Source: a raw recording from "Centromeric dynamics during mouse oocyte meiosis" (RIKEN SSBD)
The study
A collection of confocal time-lapses on SUMO, PIAS ligases, Sgo2 and PP2A at centromeres, and on centromeric cohesion, in mouse oocytes.

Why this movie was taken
It is one of several recordings of oocytes expressing mNeonGreen-PIAS(dn)-Rec8f-CENP-C, a dominant-negative PIAS tethered to kinetochores through what is, by its name, a cleavable Rec8 fragment. Companion recordings use a version named non-cleavable (nc), presumably for comparison. Left panel: fluorescence, a maximum projection of 10 planes 2.6 µm apart; green is mNeonGreen on the fusion, magenta is H2B-mCherry (chromosomes). Right panel: transmitted light, middle plane only. 0.119 µm per pixel, each field 30 µm wide. 161 frames, about 5.86 min apart, from 0 to 937.1 min; the meiotic stage at the first frame is not recorded. Jumps of the whole field are probably the microscope re-centring on the chromosomes. Images are smoothed, gamma 0.8, with one fixed contrast per channel, so a weak channel can show mostly background. Bleaching is uncorrected. 18 frames are missing and black. The recording was not chosen for what it shows and may be uneventful.

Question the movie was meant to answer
Where and when is the green fusion seen, and how do the chromosomes behave over time in an oocyte expressing it?

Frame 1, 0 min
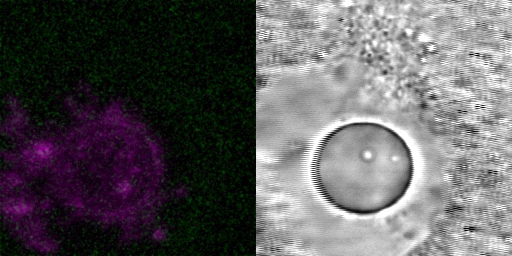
This is a fully or nearly fully grown mouse oocyte still arrested in prophase I, with its nucleus, the germinal vesicle, intact. Smooth nucleoplasm borders granular cytoplasm, and a round, dense nucleolus about 11 µm across sits inside. H2B-mCherry shows uncondensed chromatin partly rimming the nucleolus, with brighter clumps there and elsewhere in the nucleus, probably heterochromatin such as clustered pericentromeres. No individual bivalents can be made out.

From other work, rising Cdk1 activity breaks down the envelope, chromosomes condense and a spindle assembles. Homologs stay paired because Rec8 cohesin holds sister arms together beyond the crossovers. At anaphase I separase cleaves arm Rec8, while Sgo2 and PP2A keep centromeric Rec8 dephosphorylated and uncut, so sisters stay joined until meiosis II.

The fusion probes whether PIAS-dependent SUMOylation at centromeres contributes to this. CENP-C should carry the dominant-negative PIAS to kinetochores, and the Rec8 linker would presumably let separase release it at anaphase I, confining the inhibition to meiosis I. That design is my inference from the name.

The mNeonGreen channel shows no centromeric foci, only a very faint haze that is weaker over the nucleus than in the cytoplasm. This fits fusion already made but kept out of the nucleus, though autofluorescence could contribute, so absence from centromeres at low levels cannot be excluded.

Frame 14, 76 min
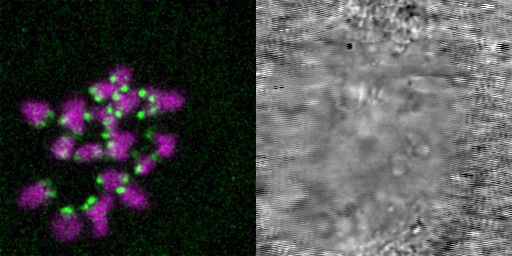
The oocyte has resumed meiosis and is now in early prometaphase I. At 29 min the nucleolus was still outlined and the cytoplasmic mNeonGreen haze was still shut out of the nucleus; by 35 min both differences had gone, so germinal vesicle breakdown fell between these frames. Rising Cdk1 activity is the likely driver. The chromatin that rimmed the nucleolus first collapsed into a tangled mass, then condensed over the next 40 min into compact, largely separate bodies, probably bivalents.

The fusion appears on chromosomes just after breakdown: a hint at 35 min, then more than 20 clear foci by 41 min, close to full brightness by about 60 min. They sit mostly at chromosome ends, as expected for kinetochores on telocentric mouse chromosomes. Loading this soon after the haze enters favours breakdown giving a ready-made cytoplasmic pool access to centromeres; Cdk1 may also promote CENP-C loading, and continuing translation could contribute.

By 76 min many outer chromosomes have their foci facing inward and arms outward. In other mouse oocytes, chromosomes move along the surface of a spherical microtubule mass to form such a prometaphase belt (PMC12457643); microtubules are unlabelled here.

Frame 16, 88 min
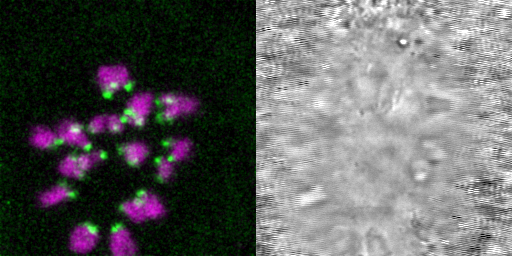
The bivalents are still in prometaphase I, and they are spreading out rather than lining up. The crowded group of 76 min has opened, leaving wider chromatin-free gaps. Most peripheral bivalents now carry their fusion foci, often as a pair, on the side facing the group's centre, with their arms pointing out. A few bodies remain in the interior, so the ring is incomplete.

In other mouse oocytes, a growing microtubule ball and outward forces on chromosome arms produce this layout before the spindle becomes bipolar; that probably applies here, though microtubules are unlabelled. Paired foci on the same side suggest that homologous kinetochores are not yet pulled toward opposite poles. One focus sits at the tip of a thin chromatin extension, possibly early pulling on a kinetochore, or just overlap in projection.

The fusion stays on centromeres at roughly similar brightness. Nothing yet suggests that homologs have separated, but fewer than 20 bodies are resolvable, so I cannot check every bivalent.

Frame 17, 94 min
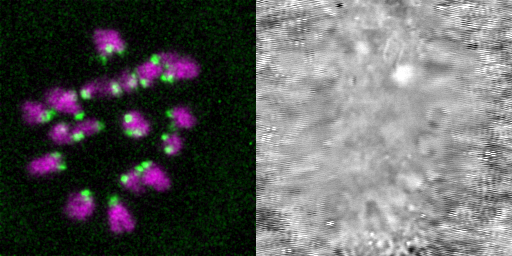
The bivalents remain in prometaphase I, and the main change is in a few individual chromosomes rather than in the overall arrangement. The group shifted together by about 3.5 µm, probably re-centring, and kept its layout. It widened by roughly 1 µm, so spreading continues slowly, with no sign of a metaphase plate.

A faint, thin stretch of chromatin near the upper edge has lengthened and now carries fusion foci along it, including one at its inner-left end. The central bivalent has foci on opposite sides. Some homologous kinetochores may therefore be starting to be pulled apart while the crossover still links them, but rotation or overlap in projection could look the same. Most outer bivalents still hold paired foci on their inward side, so stable bipolar attachment is not yet general.

The extension noted at 88 min now looks more like a separate slender body with foci near both ends, which weakens the idea of a pulled-out tip. The fusion stays centromeric, as expected before separase acts.

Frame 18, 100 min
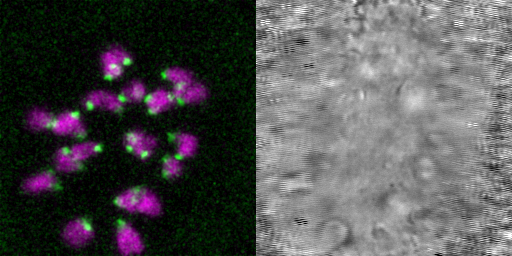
The bivalents are jostling and turning individually within the prometaphase I layout, as if their kinetochore attachments are still changing. The group drifted together by about 2.5 µm and widened by up to another 1 µm, to about 24-25 µm, so slow spreading continues and no plate has formed.

Two earlier hints of stretching need correcting: the thin stretch near the upper edge now resolves into a compact body with foci near both ends and a smaller neighbour beside it, so at least two bodies were overlapping. The central bivalent's brightest foci now lie along one side, so it probably rotated.

Foci have moved apart on a right-hand bivalent, from about 1.5 to 2.5 µm. That could be early pulling on homologous kinetochores, but tilt in the projection could explain it. The dimming of some foci, as on the lower bivalent, is probably movement between the coarse optical planes. The fusion remains centromeric, and no homologs have visibly separated.

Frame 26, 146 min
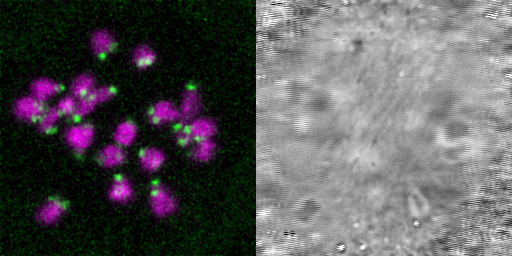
The bivalents are still in prometaphase I, shuffling without a plate. The open middle has begun to fill: several bodies occupy the interior, and a crowd gathered on the left by about 117 min. About 19 bodies are resolvable, close to the mouse's 20 bivalents and far from 40 separated homologs. The central "bivalent" at 100 min was therefore probably two overlapping ones, since it resolved into two bodies by 117 min.

A few bivalents now look stretched. One slender body kept foci at both ends from 117 to 141 min, while turning from flat to oblique, and a compact one at centre-left holds foci about 4 µm apart on opposite sides at 141 and 146 min. Their homologous kinetochores are probably being pulled oppositely while the crossover holds. The lower bivalents still keep their foci together on the inward side, so attachment is uneven.

Fine oblique streaks in transmitted light, roughly parallel to the slender bivalent, could reflect an elongating spindle, but this is a guess. The fusion remains centromeric.

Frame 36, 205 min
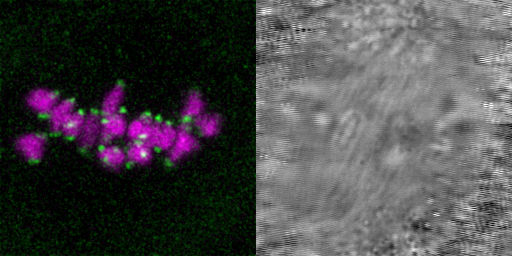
The bivalents are congressing: over this hour the scattered group has gathered into a rough metaphase I plate. Its depth shrank from about 23 to 10 µm while its length stayed near 24 µm. At 164 min two outlying bivalents, one beyond each side, still had both fusion foci facing the group; by 193 min neither side had a distant straggler.

Biorientation is probably spreading. One slender bivalent held foci about 5.5 µm apart at 158 and 164 min, then shortened by 176 min, suggesting changing tension or tilt. By 187 to 193 min several elongated bivalents lay obliquely in parallel, with foci at their ends, and many foci now border both sides of the plate. Crossovers, secured by uncut arm Rec8, would resist this pull.

Transmitted-light streaks now run clearly across the plate, strengthening the earlier spindle guess. A few bivalents still protrude, so alignment is incomplete. The fusion remains centromeric, and no homologs have visibly separated.

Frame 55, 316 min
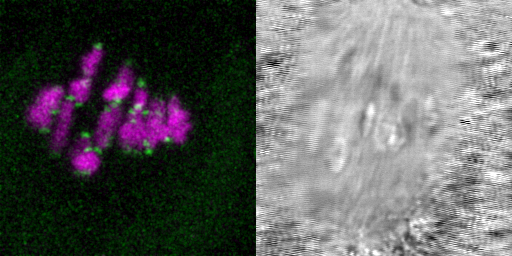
Biorientation has spread, but the bivalents have not settled into a tight metaphase I plate. By 223 min most lay parallel to the spindle streaks with fusion foci at both ends, as expected when homologous kinetochores are pulled oppositely while arm cohesion holds the crossovers. Bivalents and streaks then turned together toward a steeper angle, so the spindle probably rotated.

Since 205 min the group has shortened from about 24 to 19.5 µm, and its depth has fluctuated, from 10 µm then to 12 µm at 310 min and 15 µm now. Stretching explains part of this, but bivalents are also staggered along the spindle axis. One lay about 5 µm outside the group at 240 min and was no longer distinct by 258 min. At 316 min a stretched bivalent about 7 µm long projects toward one pole, and a rounded body on the opposite side carries its clearest foci facing inward.

This is probably continuing attachment correction and oscillation rather than anaphase: foci lie where neighbouring bodies meet, whereas separating homologs should lead with their kinetochores toward the poles. The fusion remains centromeric, but its brightest foci have faded steadily to about half their early-prometaphase level while H2B-mCherry has not. Turnover or bleaching of mNeonGreen could do this; a passing change of depth could not explain so steady a trend.

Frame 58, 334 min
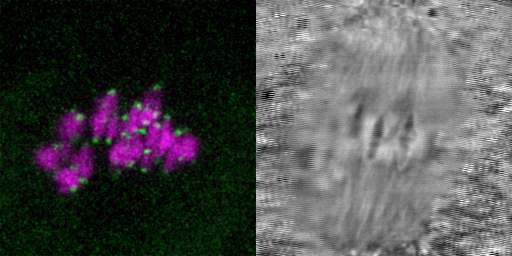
The oocyte is still in metaphase I: the bivalents are pulling back toward the plate rather than separating. The group's depth along the spindle axis fell from about 15 to 12.5 µm within the first 6 min and then held, with its length near 19-20 µm. The body that projected about 7 µm toward one pole at 316 min was about 4.5 µm between its end foci at 322 min. This looks like recoil under changing kinetochore tension, although overlapping bodies or tilt could have exaggerated the earlier length. Such shortening fits crossovers still held by uncut arm cohesin.

The rounded body on the opposite side showed foci at both ends by 322 and 328 min, so its inward-facing foci at 316 min probably did not mean faulty attachment. Alignment is still loose: the left bodies now sit nearer one pole than their neighbours, and several foci lie inside the plate.

Many end foci are clear, but as a population they remain at about half their early-prometaphase brightness. Individual foci vary with depth and orientation on top of this slow decline, so centromeres are probably carrying less fluorescent fusion than before, through turnover or bleaching.

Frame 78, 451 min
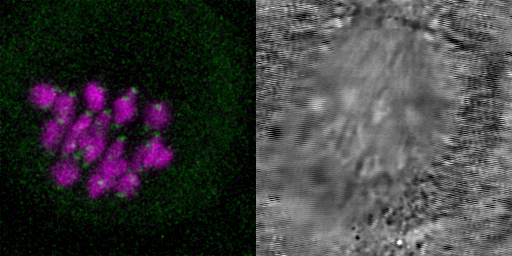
The spindle has swung so that its axis points more nearly along the line of view, and the oocyte is still in metaphase I. Between 351 and 410 min the band of bivalents broadened into an oval. At 428-433 min it was a round disc about 18 by 16 µm, with compact bodies instead of long ones and no spindle streaks. By 451 min elongated bivalents and streaks had returned, so the spindle had tilted partly back.

That end-on view resolves about 20 bodies, the mouse bivalent number, which supports intact arm cohesion. The smaller bodies mostly occupied the middle and the larger ones the rim, as described in other spindles.

The cause is unseen; actin-driven spindle movement toward the cortex is one possibility. The fusion remains centromeric, but its brightest foci have kept fading, from about half their early-prometaphase level to about 30% by 428-457 min. They stay at that level after the spindle tilts back, and H2B-mCherry changes little, so the end-on view is not the main cause. Bleaching or exchange for dimmer fusion remains possible. The fading precedes any visible homolog separation, so anaphase cleavage does not explain it.

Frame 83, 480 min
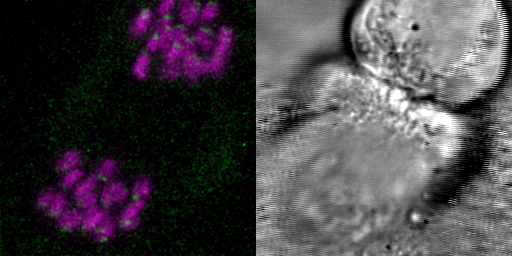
The oocyte has entered anaphase I and is already extruding a polar body. By 469 min the bivalents were side-on again, with many kinetochore foci on opposite faces of the plate. By 474 min two chromosome groups lay about 16 µm apart, widening to about 22 µm by 480 min, so most separation was fast. Separase probably cut arm Rec8, releasing the crossovers to opposing spindle pull. One chromosome lagged at 474 min but lay with the oocyte group by 480 min.

The constriction at 480 min leaves one group in a rounded lobe about 18 µm across in this focal plane. Such asymmetric division supports the earlier guess that the spindle had moved toward the cortex.

Fusion foci persist at similar brightness in both groups, at roughly a fifth of their early-prometaphase level. They were already down to about that at 469 min, so no abrupt, complete release accompanies separation. Cleavage of the Rec8 linker could still have removed part of the fusion, but depth and bleaching could also dim it. Overlap prevents counting, so whether sisters stayed paired is unresolved.

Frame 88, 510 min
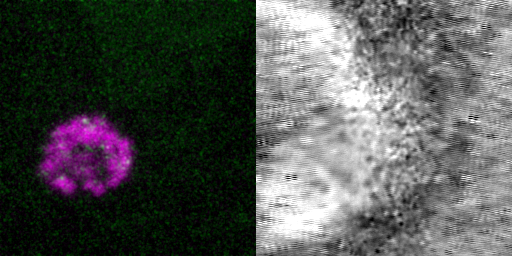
The chromosomes have finished moving apart, and the one set still in view has gathered into a compact, telophase-like ring. At 486 min the two groups were still about 22 µm apart, little changed from 480 min, and the group in full view, inside the polar-body lobe, still showed separate bodies. By 504 min the visible chromosomes had merged into a ring about 10-11 µm across, and it kept that form at 510 min. Spindle microtubules may run through its middle, viewed end-on, though they are unlabelled. In other mouse oocytes, chromosomes go from anaphase I into meiosis II without reforming a nucleus.

After 486 min the field jumped and focus probably shifted, which breaks the tracking. Granular cytoplasm now fills the 30 µm field and no lobe border crosses it, so this is more likely the oocyte's set than the polar body's. Whether cytokinesis finished is not visible.

Weak fusion foci remain on the ring, about as bright as on the anaphase groups. If the linker is cleaved as named, mNeonGreen should leave with PIAS, so these foci suggest incomplete release or fresh loading. Crowding hides whether sisters remain paired.

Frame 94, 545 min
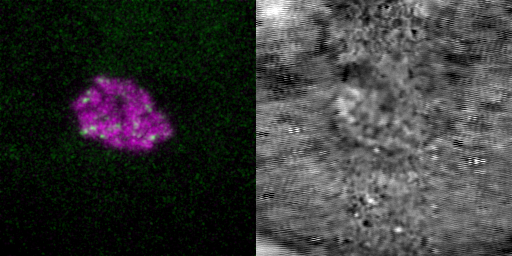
The chromosomes have left the telophase ring and packed into a solid, oval cluster, probably as the oocyte passes from anaphase I toward meiosis II. The central hole was closing by 515 min, with kinetochore foci inside it, and by 521-527 min foci were scattered across the cluster. Loss or remodelling of midzone microtubules could let chromosomes move inward, though a changed viewing angle could also fill the ring. From 533 min one end drew out into a point, with foci at its tip, perhaps early microtubule pulling on a kinetochore. By 545 min the cluster is about 12 by 8 µm, without a clear plate.

A rounded contour in transmitted light matches the cluster, but does not establish a nuclear envelope; chromatin remains dense and clumpy.

The fusion foci are about twice as bright as at 510 min. Centromeres packed together could merge into brighter spots, and reloading is possible. Non-cleavable companion oocytes also brighten in their compact clusters after anaphase I, so the gain need not involve the linker. Separase has clearly not stripped all the fusion, and Sgo2-PP2A protecting the Rec8 linker is another guess. The cluster still lies in granular cytoplasm, as expected of the oocyte's set; whether sisters stayed paired remains unresolved.

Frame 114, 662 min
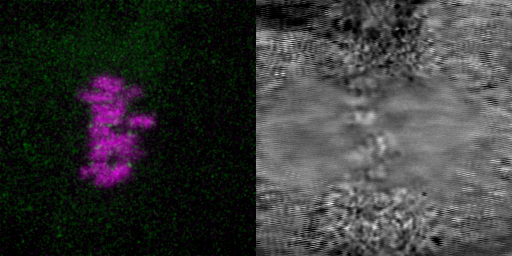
The oocyte has assembled a meiosis II spindle and brought its chromosomes to a metaphase II plate. The tight cluster opened into separate bodies by 562 min, then spread over at least 23 µm by 586 min, probably along an elongating spindle. By 621 min they had congressed into a band about 15 by 7 µm, kept thereafter although it tilted and shortened slightly. A smooth, finely streaked zone over 20 µm long flanks the plate, as expected where a spindle excludes organelles. Granular cytoplasm surrounds it without a polar-body border, so this is very probably the oocyte's set.

Several two-lobed bodies at 586 min, and then the plate itself, suggest that many sisters remain joined and bioriented. At 662 min one body projects about 2 µm from the plate; it could be oscillating or a lone chromatid.

The fusion foci dimmed sharply between 551 and 562 min, as the cluster opened, back to about their 504-510 min level. This mostly ends a brightening that came with compaction, so it does not date the release of fusion. They then fell below a tenth of their early-prometaphase brightness, but about a dozen can still be told from the haze on the 662 min plate, many near its midline, where joined sister centromeres should lie.

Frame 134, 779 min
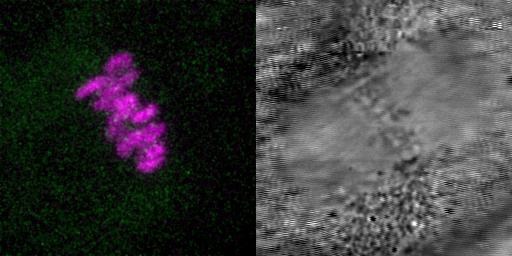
The oocyte is holding in metaphase II. In other vertebrate eggs, Emi2 keeps APC/C inhibited (PMC11811201), so separase stays off and centromeric Rec8 still joins sisters; that probably applies here. The plate has stayed about 13-15 µm long for over two hours with no lasting split. Its upper half parted into two files at 679 min but had closed by 703 min, so this was probably local jostling rather than anaphase.

After 720 min the plate and the streaked spindle zone turned together by roughly 30°, reflecting rotation of the spindle or of the whole oocyte.

Bodies project from either side and change between frames, ending with a slender one about 4 µm long toward one pole. This favours oscillating chromosomes over the lone chromatid suggested at 662 min. Many of the weak fusion foci lie inside the plate, several near its midline at 679 min, so some projections may be arms with centromeres held at the plate.

The fusion persists at a steady, low level: 11-15 foci stand out from the haze on the plate between 679 and 779 min, at under a tenth of their early-prometaphase brightness. Alignment persists too, so kinetochores still work with little fusion left on them.

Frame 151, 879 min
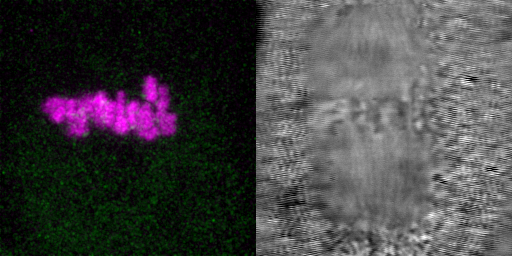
The egg is still holding in metaphase II, more than four hours after the plate formed, so nothing suggests that separase has acted on centromeric cohesin. The plate and streaked spindle turned steadily together by roughly 65°, with the chromosomes staying between two similar halves. The weak diffuse mNeonGreen haze stayed beside the same half as it turned, which favours rolling of the whole egg over rotation of the spindle within the cytoplasm, though an unseen cortex leaves this unproven.

Alignment fluctuates at the edges: at 843 min one end of the plate was loose, with a body set off by a gap, but by 879 min the plate was more compact and about 16 µm long, with two slender bodies still projecting toward one pole at that end. This is probably local oscillation or imperfect attachment; a lone chromatid cannot be excluded.

Weak fusion foci persist along the plate throughout, with about a dozen above the haze at 879 min, at the same low brightness as two hours earlier. A small centromeric pool is therefore being kept rather than still fading.

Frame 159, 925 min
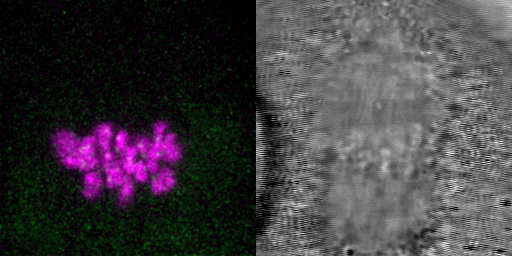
The egg is still in metaphase II, but its plate now looks open instead of edge-on. Between 879 and 908 min the main chromosome band widened from about 5 to 8 µm, with outlying bodies taking the whole group from 8 to over 10 µm, and it stayed broad through 925 min while its length held near 16 µm. Spindle tilt is the likeliest explanation: a disc turned partly toward the viewer widens this way, and spindle streaks still flank it on both sides, with no two sets moving poleward.

Real loosening could contribute. At 908 min one body stood off each side of the group; the one on the upper side was back among its neighbours by 925 min, while the rounded one opposite stayed at the edge. Roughly 20 bodies can be made out, several of them two-lobed, which fits mostly joined sister pairs rather than about 40 free chromatids, although overlap prevents a firm count.

With the plate opened, 15-20 weak fusion foci stand out among the bodies at 908-925 min, one of them distinctly bright at 908 min. The residual fusion is therefore spread over many centromeres rather than confined to one or two.

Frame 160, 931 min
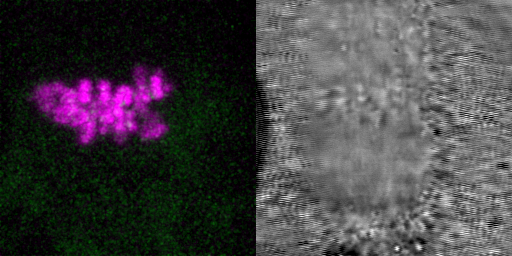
The egg remains in metaphase II, and its plate has narrowed only slightly. The whole group is about 1 µm less deep than at 925 min, roughly 9.3 against 10.4 µm, while its length is 16-17 µm. A small tilt back toward edge-on would do this, but so would ordinary movement of a few edge bodies. Several compact, two-lobed bodies now lie parallel to the spindle axis. Chromosomes and spindle shifted together by about 6 µm, probably through re-centring or egg movement, which brings one broad spindle end into view about 12 µm from the plate, bordered by organelle-rich cytoplasm.

One end of the plate is still open: two slender bodies project toward one pole, and the rounded body noted earlier sits across a gap that is about 1 µm wider. The rest of the plate has not split, so uneven attachment or oscillation is likelier than anaphase II. A local loss of sister cohesion cannot be excluded.

About 15 weak fusion foci remain among the chromosomes, little changed.

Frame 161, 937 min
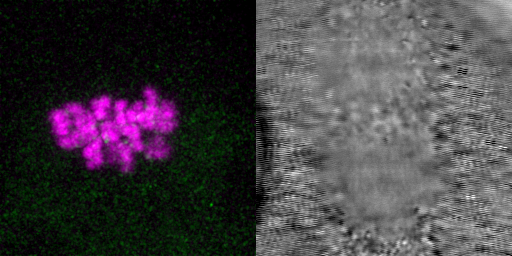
The egg ends the movie still in metaphase II, with its plate wobbling rather than dividing. The group is about 10 µm deep, back near its 925 min depth, and about 15.5 µm long, roughly 1 µm shorter than at 931 min. The slight narrowing has therefore not continued. Two-lobed bodies remain between the two spindle halves, with no poleward split, which fits joined sisters and separase still held off.

At the loose end, one body still projects about 2 µm, while its neighbour lies closer to the group and the gap to the rounded body has narrowed. This weakens the case for local cohesion loss and favours oscillation or tilt.

About a dozen weak fusion foci remain, the two clearest near mid-plate. Overall, the fusion loaded onto centromeres at nuclear breakdown, faded steadily from about 100 min, long before anaphase I, brightened briefly in the compact cluster after it, and persisted at roughly a tenth of its peak through metaphase II. The movie alone cannot test centromeric cohesion, because anaphase II never came and sisters could not be counted.

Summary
The oocyte passed from prophase I arrest to metaphase II. Its germinal vesicle broke down between 29 and 35 min, probably driven by Cdk1, and chromatin condensed into bivalents. These scattered, many with kinetochores facing inward, and were still unaligned at 146 min. They gathered into a loose plate by about 205 min. Many homologous kinetochores then lay toward opposite poles, presumably with crossovers held by arm cohesin containing Rec8. The plate was repeatedly reshaped and turned nearly end-on at 428-433 min, when about 20 bodies supported intact bivalents. Anaphase I began between 469 and 474 min, as expected if separase cut arm Rec8, and a polar-body lobe was visible at 480 min. The chromosomes formed a ring by 504 min and a solid cluster by 545 min, then reopened by 562 min. A meiosis II plate formed by 621 min and held until 937 min without anaphase II, consistent with Emi2-dependent arrest known from other eggs (PMC11811201).

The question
Partly. Before breakdown the fusion showed no foci, only a faint haze kept out of the nucleus. Foci were hinted at by 35 min and clear from 41 min, mostly at chromosome ends, as expected for mouse centromeres. They peaked at about 60-120 min, then faded to about half by 300 min and a quarter or less by 469 min, before homologs separated. They rose briefly in the compact cluster (515-551 min), fell again by 562 min, and stayed at roughly a tenth of peak on the metaphase II plate to the end.

Chromosome timing and layout are clear: congression, anaphase I, polar-body extrusion and a lasting second plate. Sister pairing is not: two-lobed bodies suggest joined sisters, but overlap prevented counting and anaphase II never came. The companions examined all carry a form of the fusion, so without an oocyte lacking it no chromosome effect can be assigned to it.

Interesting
1. Most fusion fluorescence was lost before anaphase I. Two cleavable and two non-cleavable (nc) companions also fade before it, so linker cleavage is not the main cause; turnover, bleaching or dilution could be. A third nc oocyte saw no anaphase in 879 min and levelled off near half. Just after anaphase, the three cleavable oocytes kept about 12-17% of peak and the two dividing nc ones 24-36%, as partial cleavage would predict. The fading is secure; the cleavage difference rests on five oocytes. Measure cytoplasmic and centromeric signal together, with a separately tagged CENP-C, and inhibit separase.

2. Fusion foci appeared within about 12 min of breakdown, as the cytoplasmic haze entered the nuclear area. A ready-made pool gaining access is my favoured reading; Cdk1-promoted CENP-C loading or continuing translation could add to it. Add cycloheximide before breakdown, or give the fusion a nuclear import signal and look for foci in arrested oocytes.

3. Slender bodies repeatedly projected from the meiosis II plate (779 and 937 min), while many residual fusion foci lay inside it. The bodies could be oscillating sister pairs, arms or prematurely separated chromatids; I favour oscillation, with low confidence. Count kinetochores in spread eggs with CREST staining, comparing with uninjected eggs, or track them with finer optical sections.

